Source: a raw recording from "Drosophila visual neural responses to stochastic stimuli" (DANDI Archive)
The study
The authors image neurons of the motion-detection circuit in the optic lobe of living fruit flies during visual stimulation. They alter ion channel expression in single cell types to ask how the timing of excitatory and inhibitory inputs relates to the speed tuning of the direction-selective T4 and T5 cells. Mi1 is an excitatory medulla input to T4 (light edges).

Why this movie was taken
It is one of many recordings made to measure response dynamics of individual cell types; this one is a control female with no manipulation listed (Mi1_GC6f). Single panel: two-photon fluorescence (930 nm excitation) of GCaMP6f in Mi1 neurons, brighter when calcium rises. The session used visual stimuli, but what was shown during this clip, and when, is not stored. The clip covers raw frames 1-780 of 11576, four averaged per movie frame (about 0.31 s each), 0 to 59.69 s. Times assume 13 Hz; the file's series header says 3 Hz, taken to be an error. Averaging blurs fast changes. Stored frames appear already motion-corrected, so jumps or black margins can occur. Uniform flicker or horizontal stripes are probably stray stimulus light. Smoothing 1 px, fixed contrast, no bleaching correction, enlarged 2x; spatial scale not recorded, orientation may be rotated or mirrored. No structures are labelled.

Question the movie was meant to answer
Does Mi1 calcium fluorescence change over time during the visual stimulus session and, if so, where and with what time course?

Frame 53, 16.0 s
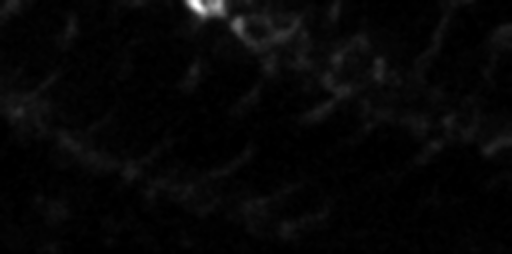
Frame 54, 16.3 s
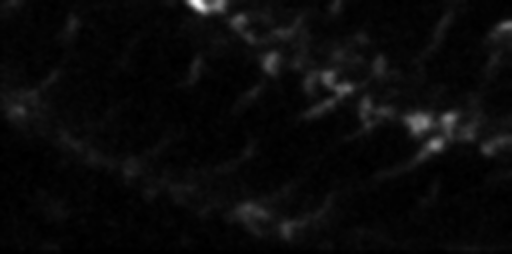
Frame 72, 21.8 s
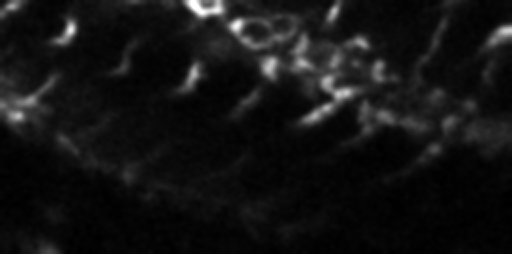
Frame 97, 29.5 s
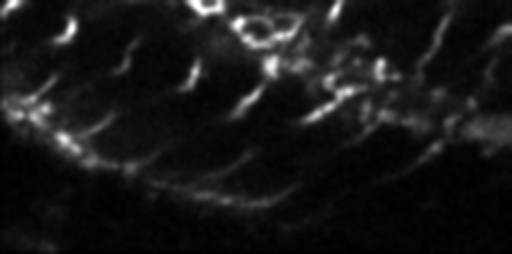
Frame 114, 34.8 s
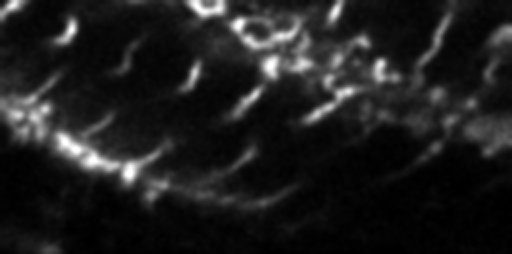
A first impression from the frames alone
Some structures fade and others appear around the slow rise, weakening the notes' case against a focal change. Seen: a faint round profile beyond the band is visible for about the first 20 s, then becomes hard to find by about 30 s. Between 18.5 and 21.8 s a diffuse patch appears at the far end of the distal zone, a spot appears at the field border, and a haze appears beside the first ring; they largely persist. The summary used the round profile's lack of brightening as evidence against drift, yet it seems to disappear. Inference: a depth shift of a few micrometres or less, or brain movement, may contribute to the apparent sustained calcium. Out-of-focus cells gaining calcium could produce the patches but not the loss of the round profile.

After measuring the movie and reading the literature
Fading spot only dims; focus shift not needed
In one recording of a fly's visual brain, a faint round body that seems to vanish as nerve cells brighten only loses part of its contrast, and because the brightening persists after a brief sideways shift of the brain has recovered, that shift does not explain it, although a small change of focus was not tested.

What cannot be tested comes first: there is no z-stack, second channel or stimulus record, so a change of depth was never measured directly.

The first reader saw a faint round body fade while a patch, a spot and a haze appeared near the slow Mi1 calcium rise. One body in one movie does dim, but remains visible to the end. Its loss against the surround is 31-41%, and only 11% without subtraction; 43-51% of the subtracted loss precedes frame 52. Its surroundings nearly double, which with fixed display contrast accounts for much of the apparent vanishing. Early bleaching, falling calcium and background cannot be separated. The body covaries with the field mean early on (r 0.41), against a purely inert bleaching object, and two of four neighbouring spots did not dim.

All three appearing structures were already raised about threefold in frames 1-2, then rise seven- to ninefold. They did not newly enter the field. That they are out-of-focus tissue gaining calcium is inferred.

The reader was right about movement. The field shifts 4-4.7 px of the enlarged picture, peaking near frame 75 and recovering by frame 115-120, more than in any of five other movies. In frames matched for lateral position before and after, 108 of 109 tiles are over 1.5 times brighter, 81 over threefold and none dimmer. Small jitter changes brightness by at most about 16% per px, too little, if linear, for such rises. Movement is therefore unlikely to be the main cause (0.75), though it can distort frames 55-115.

Several results went the other way. Five of 109 tiles match early structure poorly, against none between early quiet and active frames; the late match is lower in 73 of 109; the whole-field match drifts from 0.90 to 0.87 without recovering; jitter still alters brightness after registration. A blur control shows the correlation is insensitive to defocus. Only 5 of 12 fixed regions exceed their early maximum. A small lasting depth change remains possible (0.35).

The rise also sweeps across the field, fitted by a plane in 200 of 256 tiles. A spreading depolarisation is one reading, but this is one event with irregular order, and 2 of 12 regions kept or gained fast fluctuations. It is a lead only.

The source paper could not be opened; the record says nothing of this. The nearest opened work (PMC7318612) already describes axial-motion artefacts in GCaMP imaging. What is left is a caution about this recording: the round body is a poor focus marker, and frames 55-115 need motion correction.

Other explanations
A. Depth shift makes or largely inflates the rise (0.1). For: displacement begins as the field brightens; late match lower in 73 of 109 tiles. Against: rise in 108 of 109 tiles with 0 dimmer at matched lateral position, whereas a plane change should lose some structures. Decisive test (z-stack or second channel) cannot be run.
B. Small lasting depth change contributes locally or to the profile's loss (0.35). For: 49-57% of the subtracted loss comes after frame 52, overlapping the displacement; 5 poorly matching tiles; jitter coupling. Against: loss also occurs before displacement; in the plateau the profile does not vary with position (r -0.03 to -0.08).
C. The profile's own calcium falls, or it is contaminated by responding neighbours (0.25). For: detrended over frames 1-52 it covaries with the field mean (r 0.41; 95th percentile of time shifts 0.25, maximum 0.29). This speaks against a purely inert, bleaching body.
D. Background subtraction and display (0.3 as the largest part). Raw disc falls only 11%. If ring and disc do not share the added background, most of the loss is only apparent.
E. Saturation or splicing: no more than 0.15% of pixels in any frame saturate.

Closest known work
Nearest opened: PMC7318612 (passages): axial shifts of several micrometres alter synaptic GCaMP brightness and are corrected with an activity-independent marker. Same: the concern. Differs: mouse cortex, with z-stack and marker. Left as new: only that this particular recording has an uncorrected, reversible displacement at the onset of its rise; no new principle. PMC13425272 (search result only): second-colour protein for motion detection in Drosophila two-photon imaging. PMC3236231 (opened, passages), for the novel case only: K+ surges with depolarisation in fly brain under ouabain or anoxia, propagation not measurable; no calcium imaging. PMC5579280, PMC10683553 (search results only): spreading depolarisation in locust CNS.

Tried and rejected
Disappearance of the profile: rejected. My first statement that it dimmed mostly beforehand: withdrawn, 43-51% with broader windows. Common fading of faint outer spots: not found. A purely inert profile: doubtful, r 0.41 with field mean. Pixel correlation as proof of a constant plane: rejected, a 2 px blur still gives 0.99. Low unregistered correlation (0.69 at frames 73-80) as a plane change: mostly lateral, 0.86 registered. My statement that fixed places reach their earlier transients: narrowed, 5 of 12 exceed them.
Processing: four-frame averaging and 1 px smoothing cannot make a trend over 60 s but hide fast motion. Fixed contrast makes the dim profile look lost. The display floor clips 11% of surround pixels in frames 1-13 and 0.1% late, slightly understating the profile's loss; 8-bit steps are about 50 raw units, coarse beside it. Starting at raw frame 1 could select a start-of-recording decay. Half-pixel registration errors may cause part of the jitter coupling.

